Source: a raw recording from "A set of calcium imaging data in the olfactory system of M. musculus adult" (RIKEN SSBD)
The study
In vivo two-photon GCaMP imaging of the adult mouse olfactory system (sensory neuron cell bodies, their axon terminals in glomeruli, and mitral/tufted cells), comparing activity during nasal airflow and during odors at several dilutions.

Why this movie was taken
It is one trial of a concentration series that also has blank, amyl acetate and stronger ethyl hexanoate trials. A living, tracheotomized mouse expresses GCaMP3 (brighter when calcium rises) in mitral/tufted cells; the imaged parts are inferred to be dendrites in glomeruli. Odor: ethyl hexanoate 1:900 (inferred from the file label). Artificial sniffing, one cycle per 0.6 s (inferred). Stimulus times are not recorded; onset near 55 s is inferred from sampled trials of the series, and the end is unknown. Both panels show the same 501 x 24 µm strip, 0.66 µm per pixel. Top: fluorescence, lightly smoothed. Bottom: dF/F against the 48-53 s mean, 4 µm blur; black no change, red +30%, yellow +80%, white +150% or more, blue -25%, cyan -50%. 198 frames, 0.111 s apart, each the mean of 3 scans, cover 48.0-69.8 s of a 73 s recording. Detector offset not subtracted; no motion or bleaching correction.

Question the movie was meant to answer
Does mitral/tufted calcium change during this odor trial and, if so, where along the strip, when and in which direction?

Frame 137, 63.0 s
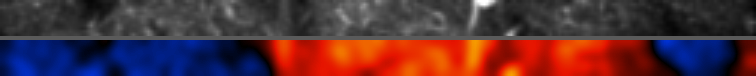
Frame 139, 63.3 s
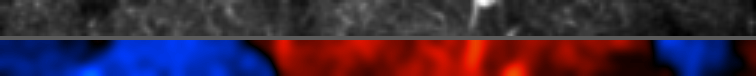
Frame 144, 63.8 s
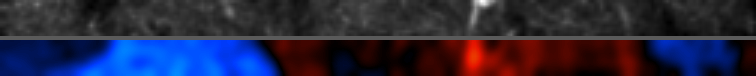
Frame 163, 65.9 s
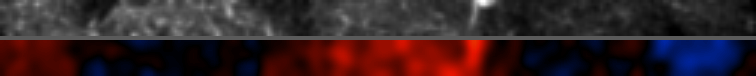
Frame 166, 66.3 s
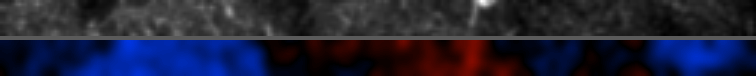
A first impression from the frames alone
A suppressed glomerulus sinks further when the odor response ends, instead of being released. Seen: the patch cycles at about 5-19% below reference during odor, drops to about 29% below at 63.8 and 64.4 s just as both responders lose their signal, then recovers sniff by sniff to about reference by 65.9 s. Inference: this is an off-response in the wrong direction for simple, immediate lateral inhibition from the responders, which should relax as they go quiet. Candidates are slow inhibition outlasting its source, a post-odor fall in sensory neuron activity, or changed airflow when the odor valve switches. The notes report a similar trough after the 1:300 trial, where the patch had been mildly raised, so the off-trough can follow either sign of odor effect.

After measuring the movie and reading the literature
An odor's end deepens one glomerulus's suppression
In one mouse, after ethyl hexanoate one unit of the smell centre went dim in all three trials: at the weakest dose it sank below the dimming already seen during the odor, while at the two stronger doses it fell from brighter than usual to dimmer than usual.

First, what is missing: there is one mouse, one trial per dilution, no valve record and no measure of sensory input or inhibition. The event is seen; its cause is untested.

Glomeruli here glow in time with each artificial sniff even without odor. Ethyl hexanoate at 1:900 lights two strongly and dims two others, the bright patch and its left neighbour. In the patch the sniff-averaged signal is about -20% late in the odor response, falls to -41% around 64 s, and recovers over several sniffs. The separately rendered color panel gives about -11% and -24%, the same twofold deepening. Fifty pre-odor cycles vary with SD 1.7% and never go below -4.4%.

Motion and leaking light do not account for it. In-plane shift is a fraction of a pixel, and even a full pixel would change the signal by under 1%. When the middle responder first jumps, the patch core barely changes; at offset the middle falls far less, yet the core falls nearly as much as it does. Axial motion was not directly excluded, but in the very sniff in which the patch sinks its left neighbour brightens.

The wording needs narrowing. A suppressed patch sinking further occurs in 1 of 5 trials. A trough after the odor response occurs in 3 of 3 ethyl hexanoate trials and in neither the amyl acetate trial nor the blank. Before the fall, the patch was dimmed at 1:900, slightly raised at 1:300 and strongly raised at 1:100; the lowest cycles were -41, -42 and -36%. A fluorescence floor may help make these alike, and the 1:100 recording ends before recovery.

One reading, at 0.4, is that odor excitation rides on a suppression that outlasts it. Against it, PMC8059884 rarely found suppressed output with excitatory input, and amyl acetate leaves no such trough. A post-odor fall in sensory input, at 0.35, is nearly as good. Inhibition from the left neighbour fits timing in two odor trials and fails in two. The blank has only a shallow, probably valve-linked, step. Simple immediate inhibition from the responders does not predict deepening as they fall.

The nearest paper opened, PMC13066794, describes after-odor patterns in mouse mitral/tufted glomeruli that are inverted relative to odor patterns, as a population result. Two of our three troughs, and the neighbour's rebound, fit that. What may be new is the exception at 1:900 and the similar depth across dilutions. The likely source paper could not be opened. This is a modest new case of a known kind that needs repeats.

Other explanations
1. Post-odor fall of sensory input, removing the airflow-driven baseline. FOR: PMC8059884 finds suppressive mitral/tufted calcium usually accompanied by less glutamate; the far glomerulus sinks to -30 to -45% after all four odor trials and nearly loses its ripple (0.02-0.12); ripple in the patch is also lowered in the trough (0.27 at 1:900 and 0.22 at 1:300, baseline 0.35-0.36). AGAINST: much of the patch's ripple remains, and at 1:900 no net activation preceded it. Probability 0.35; needs axon imaging, not possible here.
2. Inhibition from the left neighbour. FOR: same-sniff timing at 1:900; correlations -0.91 (1:300) and -0.80 (amyl acetate). AGAINST: -0.12 (1:900) and +0.21 (1:100); at 1:100 both are bright together for seconds. 2 of 4 odor trials for, 2 against. Probability 0.1.
3. Valve or airflow change. FOR: the blank shows patch +6 to +11% then -4 to -9% at likely valve times, and the far glomerulus about -25 to -30% in that window. AGAINST: no -41% trough in 1 of 1 blank, nor a new trough in 1 of 1 amyl acetate. May add a few percent. Probability as main cause 0.07.
4. Scattered light, motion, bleaching, display. AGAINST: checks, and recovery. Axial motion not directly excluded: texture correlation with baseline falls to 0.90-0.94 in the trough, but it is as low or lower during odor (0.88 at 58.8 s), so focus and real activity change cannot be separated by it. Opposite changes across a narrow gap argue against focus. Probability 0.05.
5. Simple immediate inhibition from the two responders. AGAINST: the patch deepens as they fall. FOR some role: the patch first dims in the cycle when the right responder lights at about 57.4 s. Probability as sole cause 0.03.

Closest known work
NEAREST, opened: PMC13066794. Two-photon GCaMP6f from mitral/tufted dendrites in mouse glomeruli; population patterns after odor are anticorrelated with those during odor, and the Discussion mentions suppression of glomeruli after odor offset and rebound after suppression. Same: raised-then-suppressed (patch at 1:300 and 1:100) and suppressed-then-rebounding (left neighbour at 1:900). Left as possibly new: one glomerulus suppressed during odor and deeper after it (1 trial), and a similar trough over three dilutions (1 mouse). That paper's result is a population average, so single exceptions need not contradict it; its single-glomerulus figures were not seen.
PMC8059884 (opened): glutamate and calcium in the same glomeruli; suppressed output usually goes with less glutamate. Favours rival 1; passages read do not address this trough.
PMC4219419 (opened): mitral cells occasionally show off-responses; none detected in tufted cells.
PMC6397952 (opened): some mitral/tufted cells respond to concentration decrements; awake spikes.
PMC5719977 (opened): history-dependent adaptation; no matching result in passages read.
PMC7378796 (opened): sniff-locked baseline activity, explains the ripple.
PMC3578271 (abstract only): juxtaglomerular neurons coding offset. PMC7335155 (abstract only): antagonism in sensory neurons.

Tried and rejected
Rejected: in-plane motion, repeated frames (18), clipping (7), scattered light (14, 34), valve as main cause (10, 24), left-neighbour inhibition as a general cause (18), phase as proof of hidden excitation (24).
Not rejected: axial motion by texture correlation (uninformative); a fluorescence floor. Adding a black level of 0 to 0.2 gray units to the 1:900 trial changes the lowest cycle from -41 to -23%, but keeps it about twice the pre-fall value.
PROCESSING: each frame averages 3 scans and about 5.4 frames make a sniff, so single-frame minima depend on sniff phase; cycle means and phase-matched comparison show the same fall. Blur, gamma, strip cropping and fixed contrast could alter size but not create an opposite change in neighbours. The excerpt (48.0-69.8 s) does cut off recovery at 1:100. Failed scripts in checks stopped after the outputs cited; those parts were rerun in checks.
CANNOT BE RUN: repeat of 1:900, valve log, sensory axon imaging, receptor block, other mice.

